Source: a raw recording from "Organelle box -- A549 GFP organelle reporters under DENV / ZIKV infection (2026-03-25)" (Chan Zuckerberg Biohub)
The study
Live A549 human lung adenocarcinoma cells, each well carrying one GFP-tagged organelle marker, were imaged in 3D every 6 hours on a spinning-disk confocal in two uninfected wells, a Dengue-infected well and a Zika-infected well. The collection lets organelle and cell appearance be compared between conditions over time.

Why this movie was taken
It is one of 15 uninfected control fields for the ACTB (actin cytoskeleton) marker, from well B3; no virus was added. Left panel: place for the GFP-ACTB maximum projection, but GFP was not recorded in any of the four frames, so the panel is black and says nothing about actin. Right panel: label-free phase reconstructed from brightfield, one plane only. Scale 0.353 µm per pixel, each panel about 210 µm wide. Four frames at 0, 6, 12 and 18 h after the first; filming began a few hours after virus was added to the infected wells. Cells can move, divide or detach unseen between frames, so following individuals is uncertain. No drift or focus correction was added. Fields of one well may overlap and are not independent replicates. The field was not chosen for what it shows.

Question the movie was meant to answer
How do the number, arrangement and shape of uninfected cells compare across 18 h, as a baseline for the infected wells?

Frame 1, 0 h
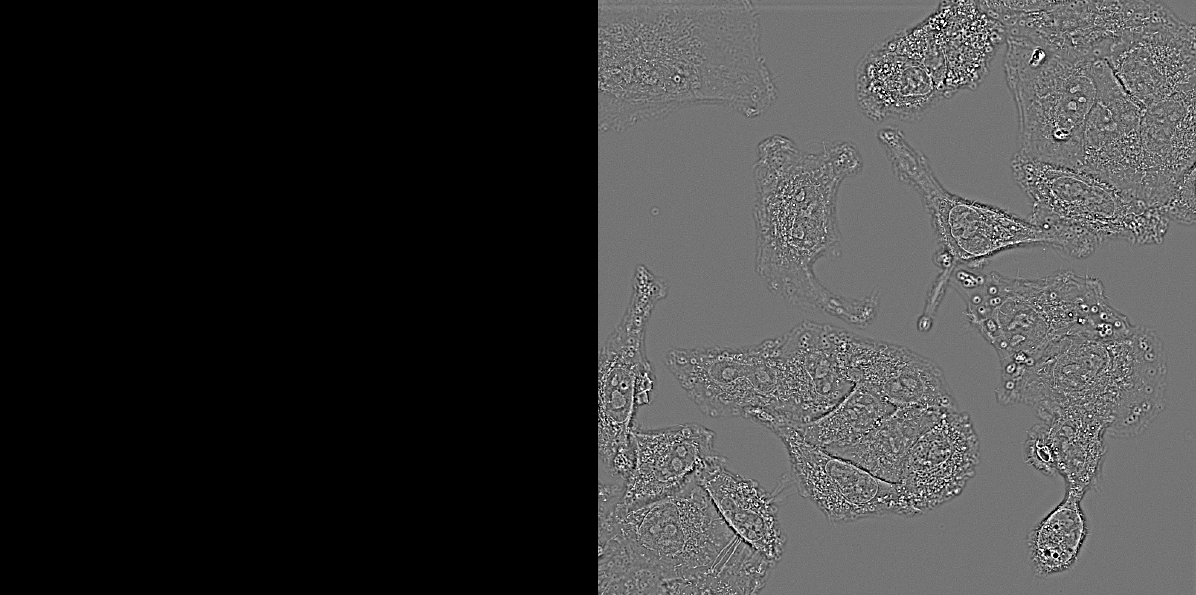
These are A549 cells, a lung adenocarcinoma line of alveolar epithelial origin, growing without virus. Actin normally shapes such cells: branched networks push lamellipodia forward, contractile bundles pull the rear in, and cortical actin supports contacts with neighbours. The cells carry GFP-tagged actin, but it was not recorded, so actin's work can only be inferred from cell outline. The label-free phase instead reports refractive differences, revealing nuclear envelopes, nucleoli and dense granules or vesicles. The series asks how cell number, arrangement and shape change over 18 h without infection, as a baseline for Dengue and Zika.

At the start the culture is subconfluent. Many cells have joined into flat epithelial islands with close-fitting borders, while others are isolated and have bare substrate to spread or migrate into. One cell between islands is drawn out into long processes, with a fan-like lamella beside its neighbour; this suggests traction and possibly migration, though a single frame cannot show movement. Clear nuclei with prominent nucleoli indicate that most cells are in interphase, and I see no unmistakable mitotic figure. The cells already differ: some are thin and smooth, others densely granular, and one cluster holds round, refractile vesicles, possibly lipid droplets or endolysosomes. Such variety therefore needs no virus.

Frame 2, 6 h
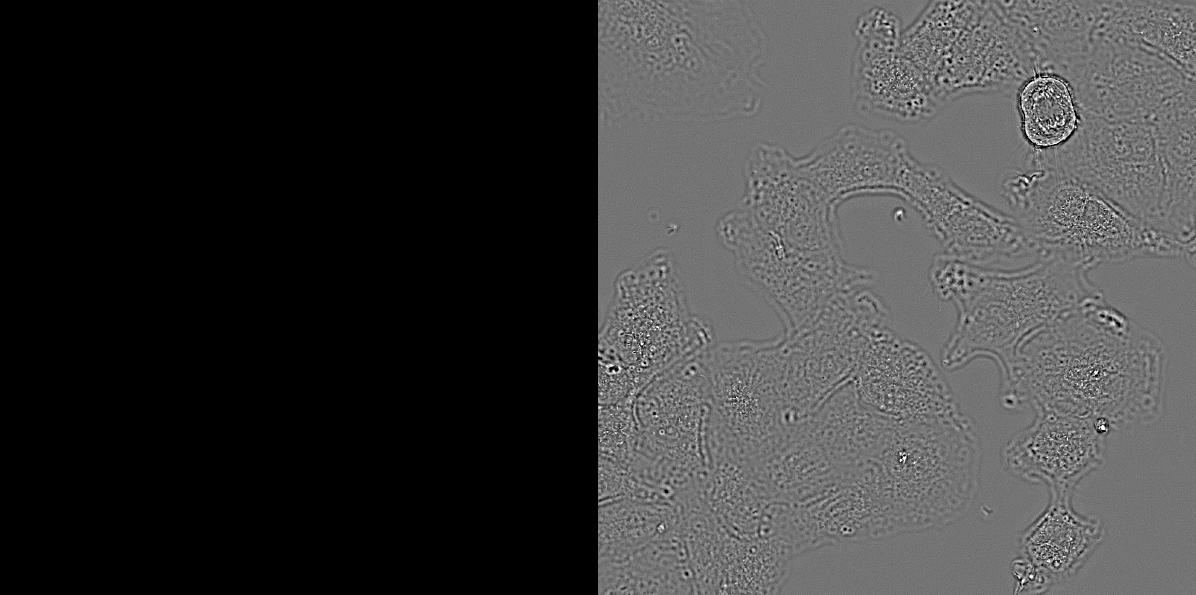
One cell beside the upper island is now dividing, direct evidence that this uninfected culture is proliferating. It has rounded up and lengthened, with two chromosome masses apart across a clear midzone and a slight waist, placing it in late anaphase with furrowing starting. In other cells, a tense actomyosin cortex drives rounding and an equatorial actomyosin ring cuts the cell in two. Thin retraction fibres still tie it to the substrate, mostly along its division axis; such fibres are known to help orient spindles and guide daughters as they respread [PMC7614879]. A flat interphase cell occupied this spot at 0 h and is probably the same one.

Elsewhere, spreading and migration have joined separate groups: the isolated cell, the elongated cell's area and the lower islands now form a nearly continuous network. This network already touches the upper island, through the elongated cell and through the vesicle-bearing cell below it. Cells cover roughly 60-65% of the field, up from about 55%. A smooth concave edge spans the gap, probably held taut by contractile actin between adhesions. Flat cells' nuclei and vesicles look fainter, largely because the focal plane has shifted, so I would not infer vesicle loss.

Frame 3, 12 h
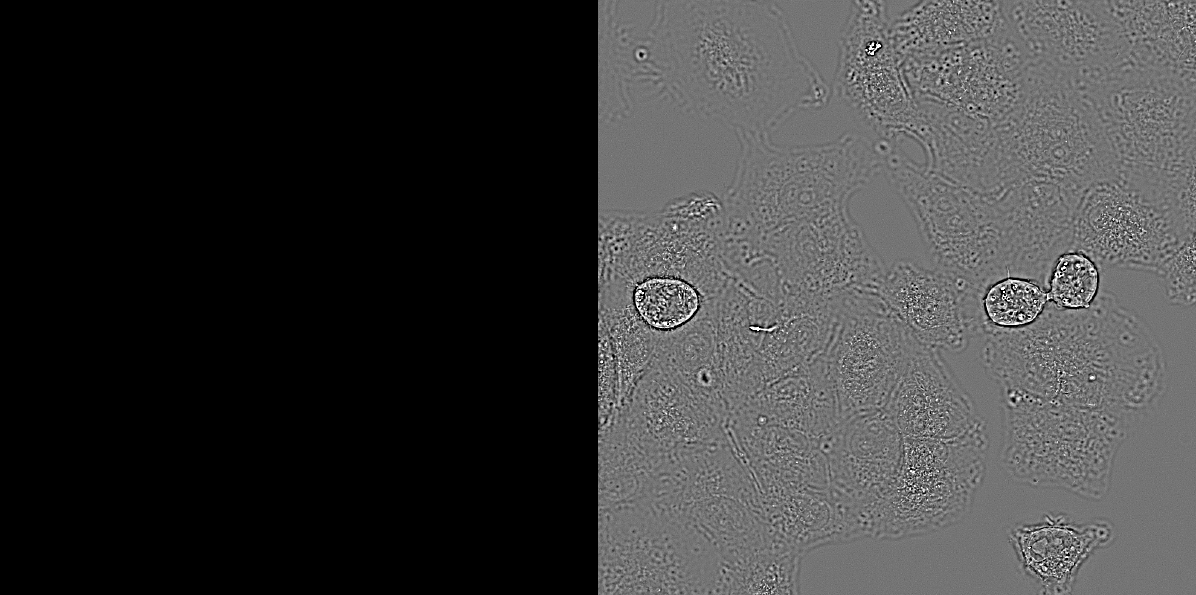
Division continues in this uninfected culture, and the cells are merging into a fuller sheet. Two rounded daughters are now joined only by a thin bridge, so furrow ingression is essentially complete but the daughters have yet to separate and respread. In dividing animal cells such a bridge is filled with microtubules, which ESCRT-III helps clear by recruiting spastin before it cuts the membrane [PMC10908825]. Both daughters hold many round vesicles, so these organelles were shared out. The parent was probably the flat cell with a vesicle cluster that lay here at 6 h. A second cell, in the left island, has also rounded up; its smooth, unblebbed rim favours mitosis over death, but I cannot stage it.

The 6 h anaphase cell is no longer rounded; flat cells fill its place, probably including its respread daughters. The upper island and the central network, already in contact at 6 h, now meet along a long border, and the wide gap between them has shrunk to a small opening. The central opening has about halved, to roughly 600 µm², likely through lamellipodial spreading plus added cells. Contacts also break: the lowest cell has lost its tether to its neighbour and now stands alone, with short arms already forming.

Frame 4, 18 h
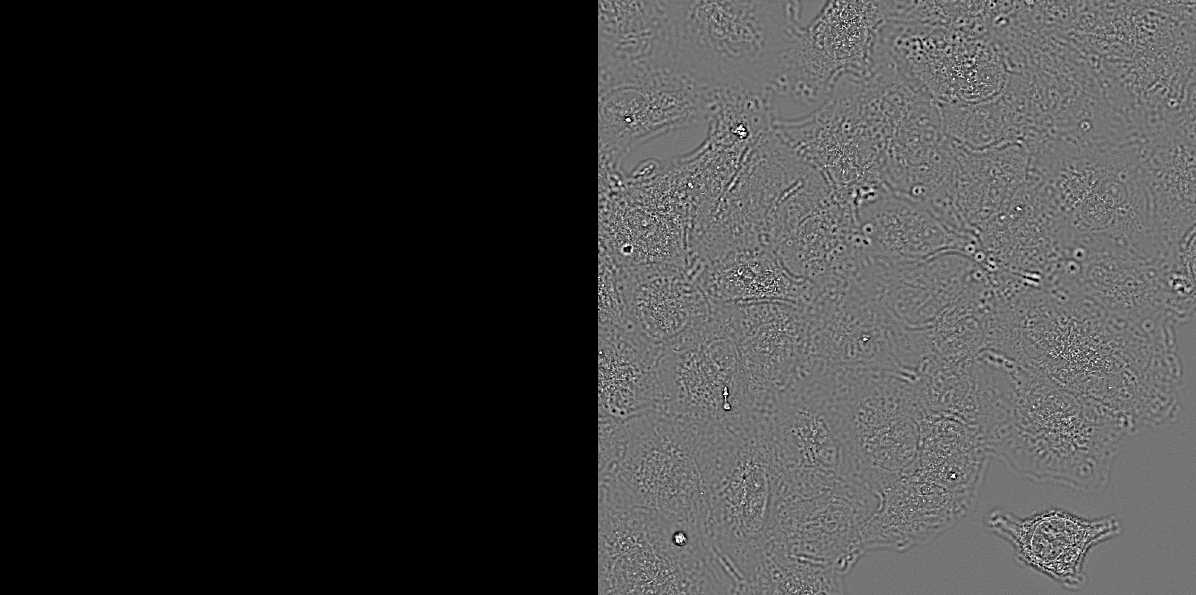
With no virus present, the epithelial sheet keeps closing and is now almost continuous, covering close to 90% of the field against about 75% at 12 h. The central opening and much of the channel beside the large right-hand cells have filled, with a thin, smooth lamella reaching across the remaining channel. This fits Arp2/3-driven lamellipodial spreading, helped by added daughters, though actin itself is unseen. Bare substrate persists mainly at the lower right and in small pockets at the upper left.

Neither the bridged daughters nor the rounded left-island cell remains rounded. Flat cells occupy both places, and round vesicles now lie scattered around the former bridge, as expected if the vesicle-bearing daughters have respread. The left cell probably completed mitosis, but six hours is too long to trace any of them. One thick, round-edged cell is cut off by the right border of the field; too little shows to tell mitosis from a compact interphase cell. I see no other mitotic candidate, which in so few cells does not show that division has slowed.

The lone lower cell stays thick and without neighbours. Its two side arms have lengthened and a shorter one points away from the sheet, with concave edges between them, probably contractile cortex pulling against adhesions at the tips. The baseline is therefore growth and spreading toward confluence, with persistent differences between cells.

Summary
Uninfected A549 cells are adhesive, migratory and proliferating; here they turned scattered islands into a nearly continuous epithelial sheet. At 0 h, flat islands and isolated cells were separated by wide bare substrate. By 6 h, spreading and migration had linked most groups, including the upper island, and a cell beside that island was in late anaphase, held by retraction fibres. At 12 h, two rounded daughters remained joined by a thin bridge, another cell had rounded up, probably for mitosis, and the upper island and central network shared a long border. By 18 h, flat cells occupied all these division sites and the central opening had closed. One lower cell lost its link to its neighbour by 12 h and stayed apart, lengthening its tapering arms. Cell division adds cells while protrusion and cell-cell adhesion close gaps. Actin networks are known to drive these shape changes, but GFP-actin was not recorded, so its part is inferred.

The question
Partly answered. Cells covered roughly 55, 64, 75 and 88% of the field at 0, 6, 12 and 18 h, and two other uninfected fields, one from the same well, filled in similarly. Cell number also rose: I could pick out about 29 cells at 0 h and about 40 at 18 h, the later count being rough because borders and nuclei were faint. Divisions at 6 and 12 h support the rise, though migration across the field boundary could contribute. Arrangement is clearest: separate islands at 0 h become a connected network at 6 h, a fuller sheet at 12 h and near confluence at 18 h. Shape shifts from many elongated or free-edged cells toward flat, closely packed ones, with transient mitotic rounding and persistent outliers. Apparent loss of granules partly reflects focus. Four frames from one field give no division rate or well-level baseline, and nothing about actin organisation.

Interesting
1. Smooth, concave margins border the central gap at 6 and 12 h, before it fills by 18 h. In other epithelia, contractile actin cables smooth gap edges while lamellipodial crawling leaves them rough [PMC4510701], so cables may help here. Low confidence: in the two other uninfected fields, GFP-actin shows no clear bright cable around most gaps, although diffuse actin could hide one. Image actin filaments and myosin every few minutes, then inhibit Arp2/3 or myosin II separately.

2. A vesicle-rich cell at 0 h lies near the site where both bridged daughters contain round vesicles at 12 h, and vesicles are still there at 18 h. They could be inherited lipid droplets or endolysosomes; lamellar bodies are less likely, since in one study A549 cells showed them at three weeks of culture but not at day 11 [PMC5085087]. Vesicles in both daughters are clear; lineage and identity are uncertain. Track divisions with lipid-droplet and lysosome dyes, adding electron microscopy.

3. The lone lower cell stays compact and thick while its former neighbour flattens into the sheet. It may have weaker cell-cell adhesion or higher contractility, or simply lack neighbours. The difference is clear, its cause unknown. Track isolated cells, stain E-cadherin and vimentin, and measure traction.

